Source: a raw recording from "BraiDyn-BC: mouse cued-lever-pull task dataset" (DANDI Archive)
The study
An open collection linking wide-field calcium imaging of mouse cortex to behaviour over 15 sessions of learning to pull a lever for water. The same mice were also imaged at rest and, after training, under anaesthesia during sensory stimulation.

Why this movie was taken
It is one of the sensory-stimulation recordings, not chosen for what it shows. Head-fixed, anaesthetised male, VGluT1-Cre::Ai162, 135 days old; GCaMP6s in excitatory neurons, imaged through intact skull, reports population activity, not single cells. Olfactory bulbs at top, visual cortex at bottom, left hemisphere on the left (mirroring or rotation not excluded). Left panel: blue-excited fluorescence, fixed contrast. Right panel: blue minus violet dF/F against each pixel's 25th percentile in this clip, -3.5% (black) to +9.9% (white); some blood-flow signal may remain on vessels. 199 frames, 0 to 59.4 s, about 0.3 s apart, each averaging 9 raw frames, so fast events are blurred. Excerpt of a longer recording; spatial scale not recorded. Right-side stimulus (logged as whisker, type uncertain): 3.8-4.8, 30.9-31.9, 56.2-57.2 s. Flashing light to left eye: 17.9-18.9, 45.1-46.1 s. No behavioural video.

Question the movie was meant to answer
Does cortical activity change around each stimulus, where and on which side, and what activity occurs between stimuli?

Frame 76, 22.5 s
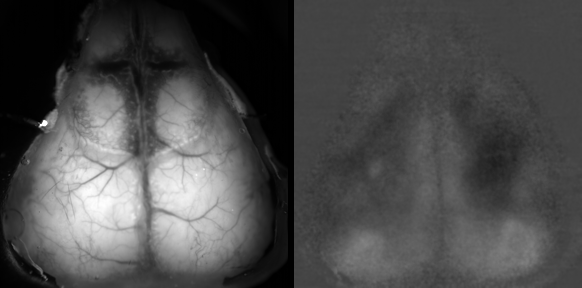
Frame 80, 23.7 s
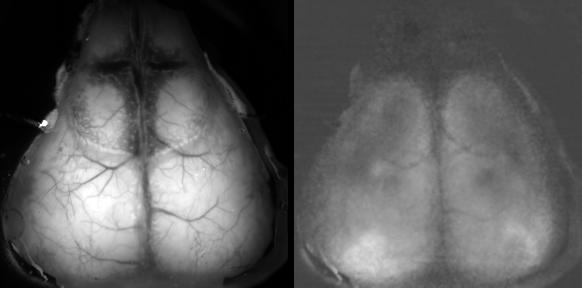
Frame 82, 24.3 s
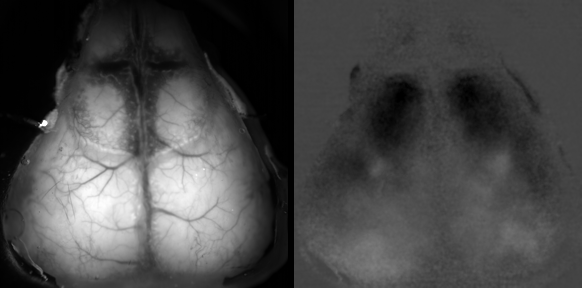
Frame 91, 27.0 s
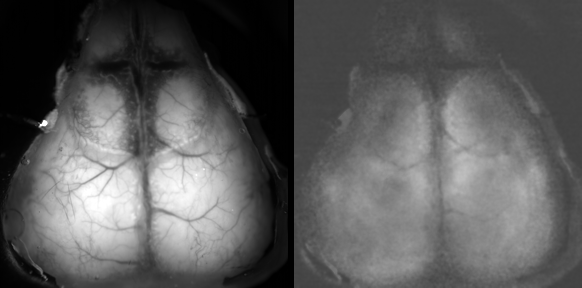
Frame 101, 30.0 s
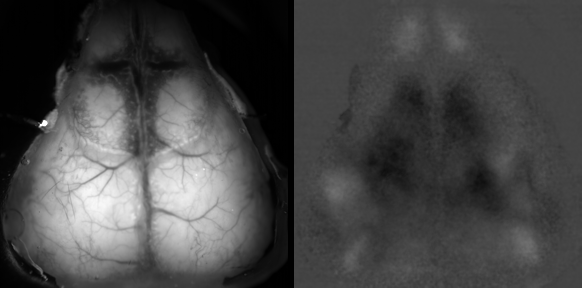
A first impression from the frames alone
The same tiny left site is an active island early and a silent hole later. Frames: a small focus beside the left parietal patch stays active at 21.9, 22.5, 23.7 and 24.3 s, while much of its surround is low or only weakly active. A matching right focus is clear only at 24.3 s. At 39.0 s a compact left-only dark spot sits at what looks like the same place while surrounding cortex is active. It is the darkest core again at 43.5 s and lies within the deep low zone at 44.1-45.6 s. The notes describe the hot focus and the 43.5 s silence separately and miss both the 39.0 s hole and the shared location. Inference: a small cortical module can uncouple from the surrounding up/down cycle in either direction. The recurrence at 39.0 s, before the deep 42.6 s collapse, means the 43.5 s hold-out is not just a consequence of that collapse. A fixed optical feature or local vessel would be a duller explanation.

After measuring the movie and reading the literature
One paw-area patch runs high, then low
In one minute of imaging of one anaesthetised mouse, a small patch of left cortex, probably the forelimb area, was first more active and later less active than its neighbours; it still rose and fell with them in two of three episodes, missed one recovery in the third, and other patches also went both ways.

Missing first: no raw violet channel, atlas registration, remaining recording or second anaesthetised session of this mouse was available, so cause and generality are untested. The finding rests on one hot and two cold episodes at one site in one minute.

Under anaesthesia neighbouring cortical areas mostly rise and fall together. One small left patch was hotter than its surroundings at 21.0-24.9 s (13 of 14 frames) and darker at 38.7-40.2 and 43.2-43.8 s. Centroids agree within a few pixels, well under the 13-30 px widths. The departures, roughly +1.0 to +1.5% and -1.3 to -2.1%, exceed pixel noise of 0.016% and keep their sign against 6 of 6 references. The mirror site was low when the left was first hot, and joined it at 24.0-24.6 s. The mirror stayed near its surround in both main holes, although it too was low at 38.1-38.4 s.

Blood or a fixed mark is unlikely: blue fluorescence carries the change, and the reconstructed violet signal moves oppositely, 1.2-1.5 s later. The frame does not drift.

The interpretation survives only in part. In 2 of 3 episodes, hot and 39 s, the patch kept following the ring (r 0.99 and 0.96, slopes 1.03 and 1.06, blue signal), so its level was offset but it did not leave the cycle. In the third it missed one recovery: from 42.9 to 43.8 s it stayed near -2.5% while the ring rose by about 1.9 points and the mirror by 2.4, then it followed again. Display clipping exaggerates this in the corrected panel, but the unclipped blue signal shows it. Other moments have equally low coupling. Frame averaging could hide faster waves, and scattered light could inflate coupling, though whole-movie coupling still reaches 0.87 at 36-50 px.

The place is probably forelimb cortex, inferred from lever-pull peaks 4-7 px away in 2 of 2 awake movies; the local, ring-corrected pull response was not significant in either.

The site is not special. It is third of 18 two-way peaks here, one of two other anaesthetised mice has a clear similar patch and the other a weak one, and awake it is unremarkable. Low zones near presumed barrel cortex preceded both holes, but no consistent path holds over the movie. The reader is right that the first hole precedes the 42.6 s collapse; the patch was relatively high at that collapse.

The source passages read do not report it. Local asynchrony under anaesthesia is known (PMC7835516, PMC5401891). What is left is one tidy example, selected from one excerpt, of a site seen both high and low.

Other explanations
1) The module uncouples in either direction (first reader). Hot direction: 0 of 1 supported (r 0.99, slope 1.03). Silent direction: 1 of 2 supported (42.9-43.8 s missed recovery), 1 of 2 not (39 s, slope 1.06; only 6 steps). Full claim about 8%; a brief silent-side hold-out about 70%. Other 6-step windows have similar or lower blue slopes (0.49 at 52.2 s, 0.55-0.57 around 41-42 s, overlapping the episode's start), so low coupling is not unique to it.
2) Vessel or blood flow: blue rises when active, violet falls later, no vessel seen. 3%. The simple subtraction may exaggerate size by about a quarter. The violet trace is reconstructed, not raw.
3) Fixed optical mark, motion or display: sign reverses, drift 0. 2%. Clipping affects 43.5-44.4 s but not the blue check.
4) Selection from continuous fluctuation and ring geometry: real and part of the main explanation. Apparent episodes at 16-17.8 and 50-51 s change size or sign with reference. No null for choosing these three moments was run.
5) Stimulus effect: hot follows left-eye light by 2-3 s (n=1 of 2 flashes); the site residual dips at 3 of 3 right-side stimuli, but both claimed holes are outside those times. About 8%.

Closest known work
Nearest opened: PMC7835516 (passages): wide-field calcium imaging in isoflurane rats; bursts start at shifting foci and stay locally asynchronous, homotopic areas highly correlated. Same: local departures from apparent global synchrony. Different: species, drug, faster waves. Left as new: only that one site was seen both high and low within 22 s, mostly with coupling kept.
PMC5401891 (opened): introduction says slow waves may be locally restricted while neighbours follow another active/inactive pattern; its data concern global motifs in mouse voltage imaging. This already states the general phenomenon.
PMC9722264 (opened): slow-wave and persistent states in mouse, medetomidine for the latter; no such site in passages read.
PMC5648115 (opened): band-dependent calcium networks in anaesthetised and awake mice, with fluorescence later reduced by blood absorption; averages, not single events.
PMC5328594 (opened): spontaneous motifs and named limb/barrel modules in mice; no hot/cold reversal in passages read.
Abstracts only, not opened: PMC4686423, PMC6342525 (thalamic reticular control of local slow waves), PMC7329332.

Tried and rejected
Not possible here: raw violet channel, atlas registration, the rest of the 15 min, a second anaesthetised session of this mouse, electrophysiology. The single ring was rejected as sufficient because the parietal patch touches it; six references used. A peak count in a check returned plateau duplicates and was dropped. My first coupling figure for 43-46.2 s (slope 0.59) came from clipped data; in blue that window is 0.97, and the lost coupling is confined to about 42.9-43.8 s. A fixed barrel-to-forelimb path was not supported. The pull residual was not significant. Left-right residual correlation was 0.37 here, 0.06 and -0.11 awake, not interpreted. rec_16131095 was not opened.
PROCESSING: each frame averages 9 raw frames, so faster travelling waves could look like simultaneous offsets; fixed per-pixel percentile baselines shift levels but cannot reverse sign over time; the 60 s excerpt makes the 'early' and 'late' order arbitrary.

